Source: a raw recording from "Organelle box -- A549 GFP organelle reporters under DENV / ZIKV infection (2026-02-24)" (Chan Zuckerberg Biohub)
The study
Live A549 human lung adenocarcinoma cells, each well carrying one GFP-tagged organelle marker (MAP4, TOMM70, VPS35, ATG101, RAB11A or PEX3), were imaged in 3D every 6 hours on a spinning-disk confocal with Dengue virus, with Zika virus, or uninfected in two replicate wells.

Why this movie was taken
It is one of 9 Zika fields (well D6) with this marker, part of a systematic collection and not chosen for what it shows. Left panel: GFP-PEX3, a peroxisome marker, as the archive's maximum projection, which may not span the cells' whole depth; it is reduced in size, shown at gamma 0.7 with fixed contrast, and the brightest parts can saturate. Right panel: label-free phase of the same field, one plane. Scale 0.352 µm per pixel. Four frames, at 0, 6, 12 and 18 h after the first; filming began a few hours after virus was added, dose not given. No channel reports which cells are infected. Cells can move, divide or detach unseen between frames. Bleaching, drift and focus are not corrected. Fields of one well may overlap and are not independent replicates.

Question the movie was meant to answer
In a Zika-exposed well, do the amount, brightness or distribution of the peroxisome signal, or the cells' shape and number, change over 18 h, and does any change differ from that in uninfected or Dengue wells?

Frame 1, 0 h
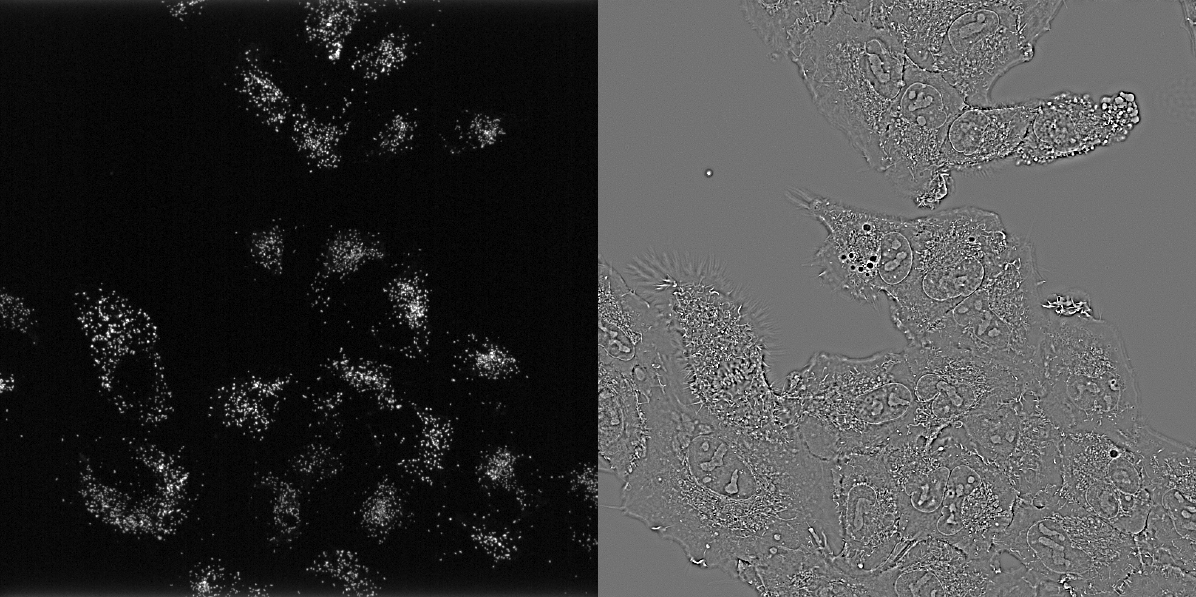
These A549 lung epithelial cells carry GFP-PEX3, a peroxisomal membrane protein that, in other work, anchors PEX19 so that newly made membrane proteins can be inserted. Peroxisomes shorten very-long-chain fatty acids, help make ether lipids and detoxify hydrogen peroxide, and they also host MAVS, an antiviral signalling adaptor. Cells keep their number in balance through growth, fission and pexophagy. Zika replicates on remodelled ER, and flavivirus capsid proteins have been reported to bind PEX19 and lower peroxisome abundance, so the experiment asks whether this population shrinks, dims or relocates.

At this first frame, already a few hours after virus was added, the cells hold abundant, separate, dot-like peroxisomes gathered around their nuclei; in the large spread cell at the island's edge they form a crescent beside the nucleus. Marker brightness and number differ between cells, probably reflecting expression, size and depth as much as physiology. Most cells are flat and joined in islands, with clear nuclei and nucleoli. A granular cell fringed with fine spikes, probably retraction fibres, and a blebby, rough-surfaced cell at an island's tip look stressed or contracting, yet both retain peroxisomes. Neither can be assigned to infection, since ordinary stress or detachment would look similar.

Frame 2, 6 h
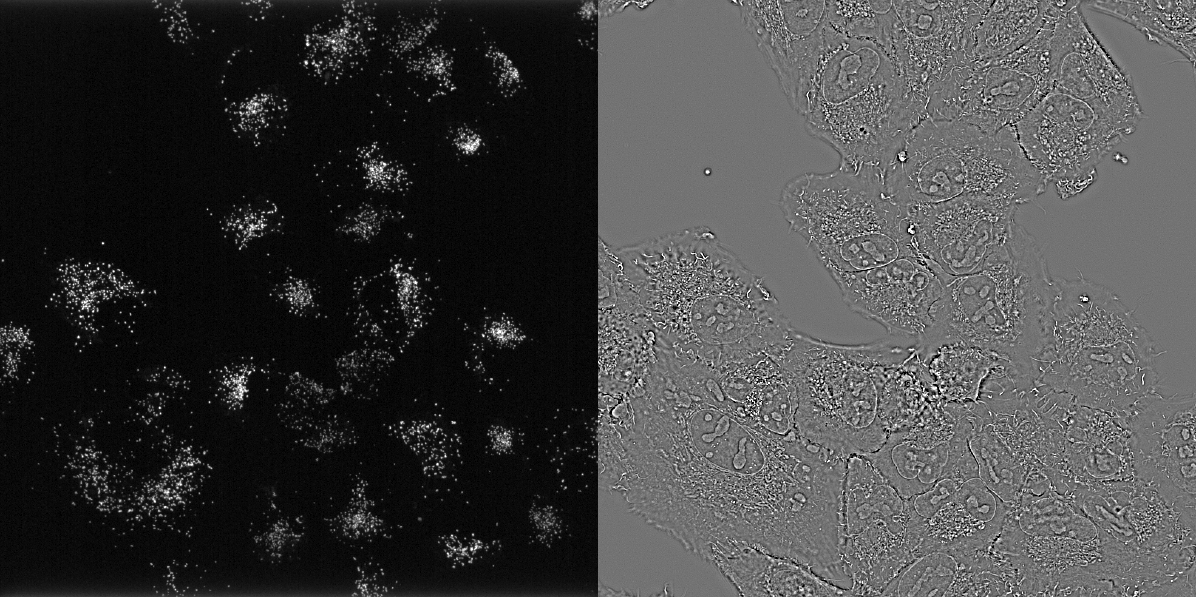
The epithelial sheet is spreading and knitting together, with no sign yet of general peroxisome loss: cells now cover about three quarters of the field, up from two thirds, and PEX3 signal per covered area is nearly unchanged. The two islands that were separated by bare substrate are now bridged by flat cells with clear nuclei, probably through migration and spreading; division may contribute, but none is caught across this six-hour gap. The spiny, granular cell and the blebby tip cell are gone as such, and flat, nucleated cells occupy their places. If these are the same cells, their earlier look was reversible, perhaps rounding or re-spreading, rather than death.

PEX3 still marks abundant separate puncta. In the large edge cell they form a broader, looser arc beside the nucleus, while a cell near the former blebby tip holds a tight, bright juxtanuclear cluster. Such differences probably reflect cell shape and microtubule-based positioning, with crowding raising apparent brightness. At the junction two adjacent rough, contracted-looking cells lie over dimmer puncta, roughly where one flat cell with a brighter peroxisome arc had been. They could be daughters of an unseen division that have not yet re-spread, or neighbours contracting under stress; their height probably dims the signal, and infection cannot be assigned.

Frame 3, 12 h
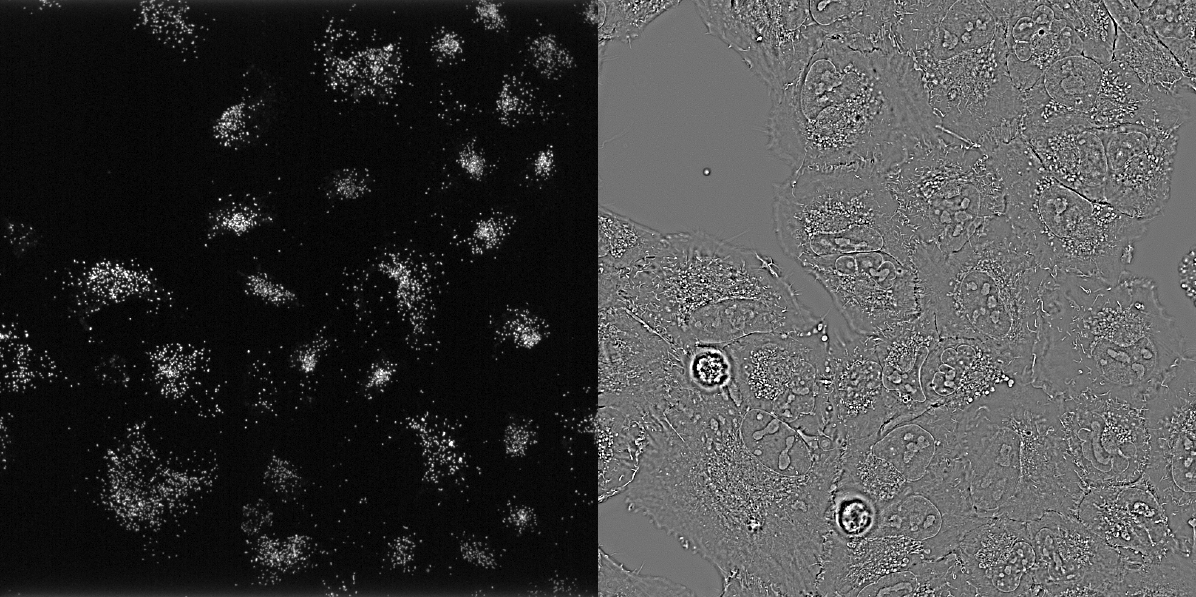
The sheet keeps closing, now covering nearly nine tenths of the field, and most cells retain plentiful, separate peroxisomes, so I see no population-wide loss. Flat cells now occupy much of the formerly bare substrate at the upper island's outer edge, probably through migration and spreading, with unseen divisions possible.

Two cells or cell remnants on the lower island appear as compact, refractile bodies filled with coarse globules, only about 10–14 µm across. Each coincides with a faint patch of PEX3 puncta, unlike the bright clusters of flat neighbours. Shrunken, dying cells lifting off the sheet fit best; they look too small and too coarsely globular for ordinary mitotic rounding. Height outside the projection could explain the dimness, so it need not mean peroxisome loss. Their infection status is unknown.

At the junction, two flat, nucleated cells with tight, bright peroxisome clusters of nearly equal signal replace the rough, dim pair. If they are the same cells, they re-spread rather than died, and their similar shares would suit daughters of an unseen division. In the large edge cell, the broad arc has gathered into a fuller patch while its total marker signal stays about the same, so microtubule motors and cell reshaping probably moved existing peroxisomes.

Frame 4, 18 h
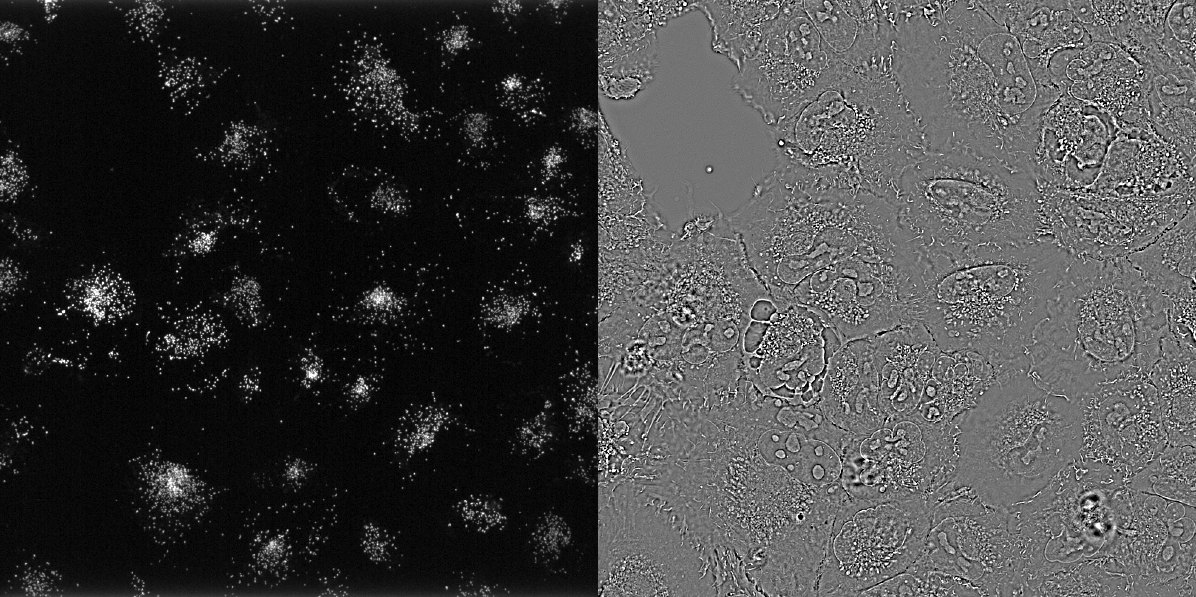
The epithelial cells have nearly enclosed the remaining bare substrate, covering about 95% of the field, and most still carry abundant, separate PEX3 puncta, so this field shows no population-wide peroxisome loss by 18 h.

In the large edge cell, the broad patch has condensed into a radial cloud beside the nucleus, its spread roughly halved from about 14 to 8 µm while its total signal fell only slightly. The granular cytoplasm draws in with it, so this looks like a general gathering of organelles, probably toward the microtubule-organising centre by dynein as the cell reshaped; crowding can explain the brighter core without new biogenesis.

The two compact, refractile bodies are gone as such. Several rough, granular clumps now lie on or between cells of the sheet, at least one of them far from either earlier body, so further cells have probably fragmented or shed debris. Death fits better than mitosis, though detachment and drift from elsewhere cannot be excluded.

One cell beside the clumps has a thick, contracted-looking margin and large clear compartments at its edge, yet retains scattered puncta, some lined along its border. In the upper island, a pair that was flat at 12 h is now also rough and thick-edged, with clear gaps in or around one of them and dimmer puncta there. Zika can cause vacuolation in other work, but these could be blebs, retraction or trapped fluid, and dimness may reflect height. Without an infection marker, none of this can be assigned to virus.

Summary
Peroxisomes break down very-long-chain fatty acids, help make ether lipids, detoxify peroxide and host the antiviral adaptor MAVS. In other work, PEX3 anchors PEX19 for membrane-protein insertion. Flavivirus capsid proteins bind PEX19, but in A549 cells Zika capsid lowered peroxisome number even when it could not bind PEX19 (PMC8874546), so the route is unsettled.

At 0 h, A549 cells formed separate islands covering about 65% of the field, with abundant PEX3 puncta mostly near their nuclei. By 6 h the islands had joined; a spiny cell and a blebby cell were replaced by flat cells, possibly the same ones re-spread, and a rough, dim pair at the junction gave way by 12 h to two flat cells with matching clusters, perhaps daughters of an unseen division. The sheet kept closing to about 95% cover at 18 h. Peroxisomes stayed punctate and plentiful, with large differences between cells. In one large cell they went from a crescent (0 h) through a broader arc (6 h) and a filled patch (12 h) to a radial cloud (18 h), probably through microtubule transport. Two small refractile bodies at 12 h and several granular clumps at 18 h, with newly contracted, thick-edged cells, suggest some cell death or injury but do not prove it.

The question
The movie answers the question partly. Total PEX3 signal rose by about a third as cells filled the field, but signal per covered area changed by only about 6%, and punctum density and typical punctum brightness stayed within about 10% of their starting values. Peroxisomes per cell were not measured. The typical spread of a cell's cluster hardly changed (about 5.9 to 5.3 µm), so the large cell's condensation is an individual event.

Three uninfected fields from two wells, one Dengue field and a second field of this Zika well behaved similarly: cover rose everywhere, puncta persisted, and signal per area changed by 14% or less. Punctum density rose more in two uninfected fields, but the ranges overlap. I therefore see no clear Zika-specific change in amount, brightness or distribution. Clumps and contracted cells were more evident at 18 h in the two Zika fields than in the uninfected ones, which were not free of contracted cells; this is an impression from few fields. A small or infected-cell-only loss could be missed, because infection is unmarked. The time may also be short: losses of 60–70% were reported at 48 h in Zika-infected astrocytes (PMC6678468).

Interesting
1. Peroxisomes gather centrally in the large cell as the sheet closes around it, with their spread halved between 12 and 18 h, little change in total signal, and granular cytoplasm following. Loss of free edge may reposition its microtubule-organising centre. Alternatively, Zika gathers replication vesicles and ER at that centre in A549 cells (PMC13288479), which could carry or crowd other organelles. Compact clusters are common in uninfected cells, so the shape alone is not a sign of infection. Imaging tubulin, pericentrin and viral antigen, with dynein inhibition or patterned edges in uninfected cells, would separate these.

2. What appears to be the same large cell has elongated or branched nucleoli at 0–12 h but several round ones at 18 h. This could reflect reduced ribosomal RNA synthesis or nucleolar stress, but focal plane or mistaken identity could also explain it, and uninfected cells show both shapes. My confidence is low. Fibrillarin imaging, nascent-RNA labelling and viral-antigen staining, compared with uninfected cells, would help.

3. At 18 h a cell with a thick margin has large clear compartments at its edge while some puncta line its border, and one of a contracted pair elsewhere shows clear gaps and dimmer puncta. These may be vacuoles, blebs, retraction or trapped fluid. A second Zika field shows similar cells; an uninfected cell with clear compartments also occurs, so the sign is not specific. Membrane, ER and endolysosomal dyes, a fluid-phase tracer and viral-antigen staining in 3D would distinguish these.

